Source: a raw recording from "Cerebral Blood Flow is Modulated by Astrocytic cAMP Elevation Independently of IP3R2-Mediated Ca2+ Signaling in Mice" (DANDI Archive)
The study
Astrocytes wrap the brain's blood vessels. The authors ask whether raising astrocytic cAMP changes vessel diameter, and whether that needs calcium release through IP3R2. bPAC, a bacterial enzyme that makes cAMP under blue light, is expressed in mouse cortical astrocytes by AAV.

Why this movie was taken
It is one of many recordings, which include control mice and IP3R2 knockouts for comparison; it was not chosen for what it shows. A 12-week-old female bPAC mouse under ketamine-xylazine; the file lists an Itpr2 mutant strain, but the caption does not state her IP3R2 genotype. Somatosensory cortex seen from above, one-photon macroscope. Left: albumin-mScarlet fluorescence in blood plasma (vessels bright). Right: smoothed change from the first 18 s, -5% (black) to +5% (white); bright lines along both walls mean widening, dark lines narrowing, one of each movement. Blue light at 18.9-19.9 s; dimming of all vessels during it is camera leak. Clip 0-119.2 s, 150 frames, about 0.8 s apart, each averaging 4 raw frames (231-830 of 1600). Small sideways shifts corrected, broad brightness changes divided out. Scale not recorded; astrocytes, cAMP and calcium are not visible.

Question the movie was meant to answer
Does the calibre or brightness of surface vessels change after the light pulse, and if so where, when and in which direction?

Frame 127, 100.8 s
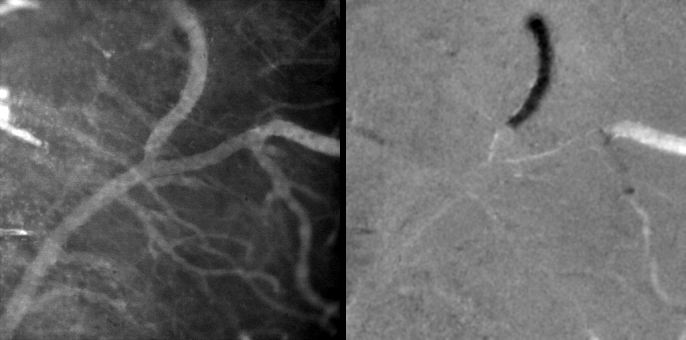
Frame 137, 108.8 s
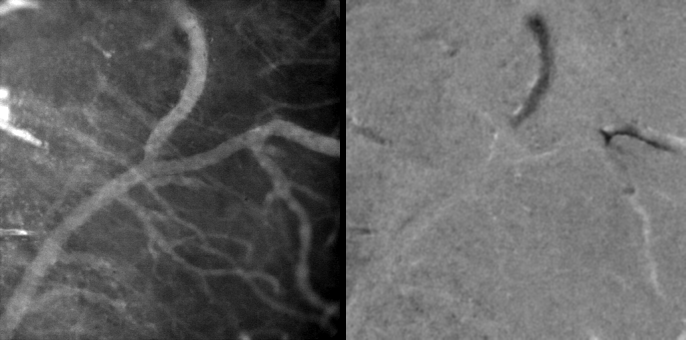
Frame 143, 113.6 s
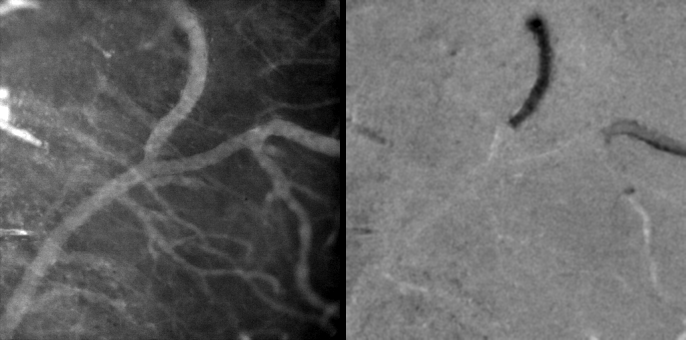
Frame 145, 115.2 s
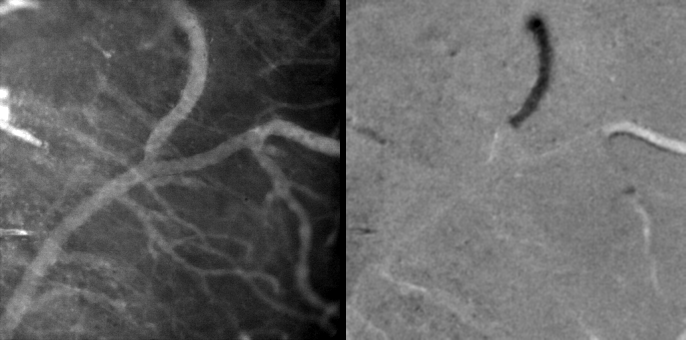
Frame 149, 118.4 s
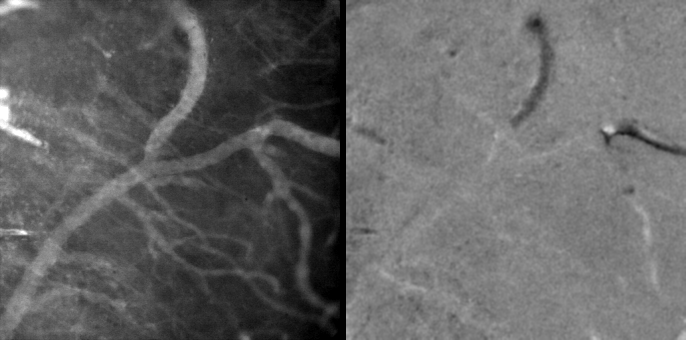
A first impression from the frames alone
The link dims before a red-cell-rich thread appears on the same side of the right limb. Seen: the link and its mouth begin to dim by 98.4-100.8 s while the right limb is strongly plasma-bright. At 108.8 and 118.4-119.2 s a Y- or hook-shaped dark mark at that mouth continues as a dark thread along the limb's lower side, the side on which the link joins. Collapse of plasma signal begins there and spreads outward. Established: in low-inertia flow, merging streams stay side by side. Inference: red-cell-rich blood may enter from the link and hug the near wall, which would mean outward flow in this limb during those moments, opposite to the inward-leading rises at about 105.6 and 115.2 s. Intermittent reversal is therefore possible; a progressive change in packing is an alternative.

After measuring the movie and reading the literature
Blood may briefly reverse in a brain-surface vessel
In one mouse, brightness changes in a brain-surface vessel tended to travel towards a junction, but twice within ten seconds a dark, probably red-cell-rich stream spread out of the junction along one side, as if flow had briefly reversed.

Two tests this claim needs could not be run: blood velocity, because only frames averaged over 0.8 s are available, and the identity of the vessel. What follows is one vessel in one mouse, with two events.

Plasma is fluorescent here, so a darker stream inside a vessel most likely carries more red cells. Late in the movie the right limb, until then unusually bright, goes dark along its lower side. This is real: six percent in one frame against one percent before the light, with the trough inside the lumen and the walls nearly still. It happens at 108-109 s and at 117.6-118.4 s, clearing in between.

That the red cells come from the link is not shown. The link's dimming is small, starts near 84 s, and its fast part is about as large in bare tissue, a side effect of dividing out broad brightness. When the mouth darkens the link does not. Trunk and link are equally dark, so either could feed the thread.

Reversal is better supported, but not proved. Both collapses, 2 of 2, start at the junction and spread outward. Earlier changes tend to reach the outer end first: the pooled asymmetry excludes zero, and simulated averaging without delay gives none. Taken singly, most are too small to call: away from the mouth, 5 of 23 are outer-first, none inner-first and 18 unclear; with the mouth included, 1 of 25 is clear. Two rises between the collapses are also outer-first. The upper limb runs inward throughout, and the side branch outward late on, so the method is not locked to one sign.

If limb blood runs in, it must leave somewhere. Trunk and link follow no more than the halo. A small vessel beside the mouth does, while 8 of 8 patches at equal distance do not, though only after 84 s. My untested inference is a meeting point of two streams, which sometimes tips so that junction blood runs out along the inner wall.

The main rival is steady outward flow with changing red-cell partition at the fork (abstracts). It explains the thread, and the many unclear steps do not speak against it; the pooled inward order does. Averaging four raw frames cannot create opposite orders in one vessel, but it does blur speed, and the estimates disagree. The excerpt ends during the second event.

The nearest paper I opened describes healthy mouse brain collaterals with slow flow moving to-and-fro one to ten times a minute. Only the look of it in plasma imaging would be new. None of five other movies shows it, though no matching junction was identified. Nothing ties it to the light pulse 89 s earlier. The source paper could not be opened; its record is silent.

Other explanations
1. Steady outward flow with changing red-cell partition at a diverging junction, about 24%. For: thread on the inner wall, unchanged trunk, 2 of 2 collapses outward, and most earlier single steps show no clear direction. Against: pooled outer-first asymmetry for 107 s, and 7 of 27 clear outer-first steps including the rises at 110.4 and 114.4 s.
2. Steady inward flow with a progressive change in packing, about 10%. For: the outer-first steps. Against: both collapses inner-first by more than 8 standard errors; no trunk or link response beyond halo.
3. Cell cluster or embolus at the mouth casting a wake, about 5%. For: Y-shaped mark at the apex. Against: it clears in 1-2 frames and re-forms.
4. Displacement, narrowing or processing artefact, about 1% for the thread. Against: still walls, trough inside the lumen. The halo does explain much of the fast link dimming.
5. A bPAC effect: untested. Onset is 89 s after the pulse, in one movie without its own control.

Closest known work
Nearest: PMC6695737 (opened): mouse brain collaterals without obstruction have no flow or slow flow oscillating to-and-fro about 1-10 times a minute. Same: reversing flow in healthy mouse surface vessels. Differs: velocity in identified collaterals; no plasma label or side thread in the passages read. Left as new: only how a possible reversal looks in plasma-label imaging.
PMC9232412 (opened): review; flow in leptomeningeal anastomoses is low, intermittent, bidirectional. Differs: general statement; this vessel is not identified as an anastomosis.
PMC7067739 (opened): flow reverses in rat pial collaterals after arterial occlusion, by line scans. Differs: provoked by stroke, measured directly.
PMC5114676, PMC11480766 (abstracts only): red-cell phase separation and lingering at bifurcations in microchannels; closest to rival 1.
PMC10487464 (abstract only): related Opto-Gq vessel-diameter study. PMC9606131 (abstract only): albumin plasma label, method only.

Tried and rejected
Wall movement as cause of the thread: walls nearly still. Link dimming as a transported dark packet: link core -0.16% while the mouth is -2.1%. Fast link-limb anticorrelation as a plasma trade-off: mostly halo. Steady outward phase separation, my first reading: demoted by pooled outer-first order, not excluded.
AGAINST MY READING: 18 of 23 earlier single steps (24 of 25 with the mouth) have no clear direction. The 107-119 s window as a whole is inconclusive, 0.49 [-0.65,1.13]. The 106.4 s rise is unclear in the unselected count (z 0.6, 1.5) although +0.086+-0.024 over two frames in a check. The main part of the rise at 115.2 s is directionless (+0.014+-0.017), though its onset at 114.4 s is outer-first (z 6.7-10.9). Front speeds disagree: pooled lags span about 0.13 s along the limb, single events imply 100-215 px/s. The upper side of the limb does not darken as fully reversed flow might predict. The mouth vessel did not follow the limb before 84 s (0.002+-0.032).

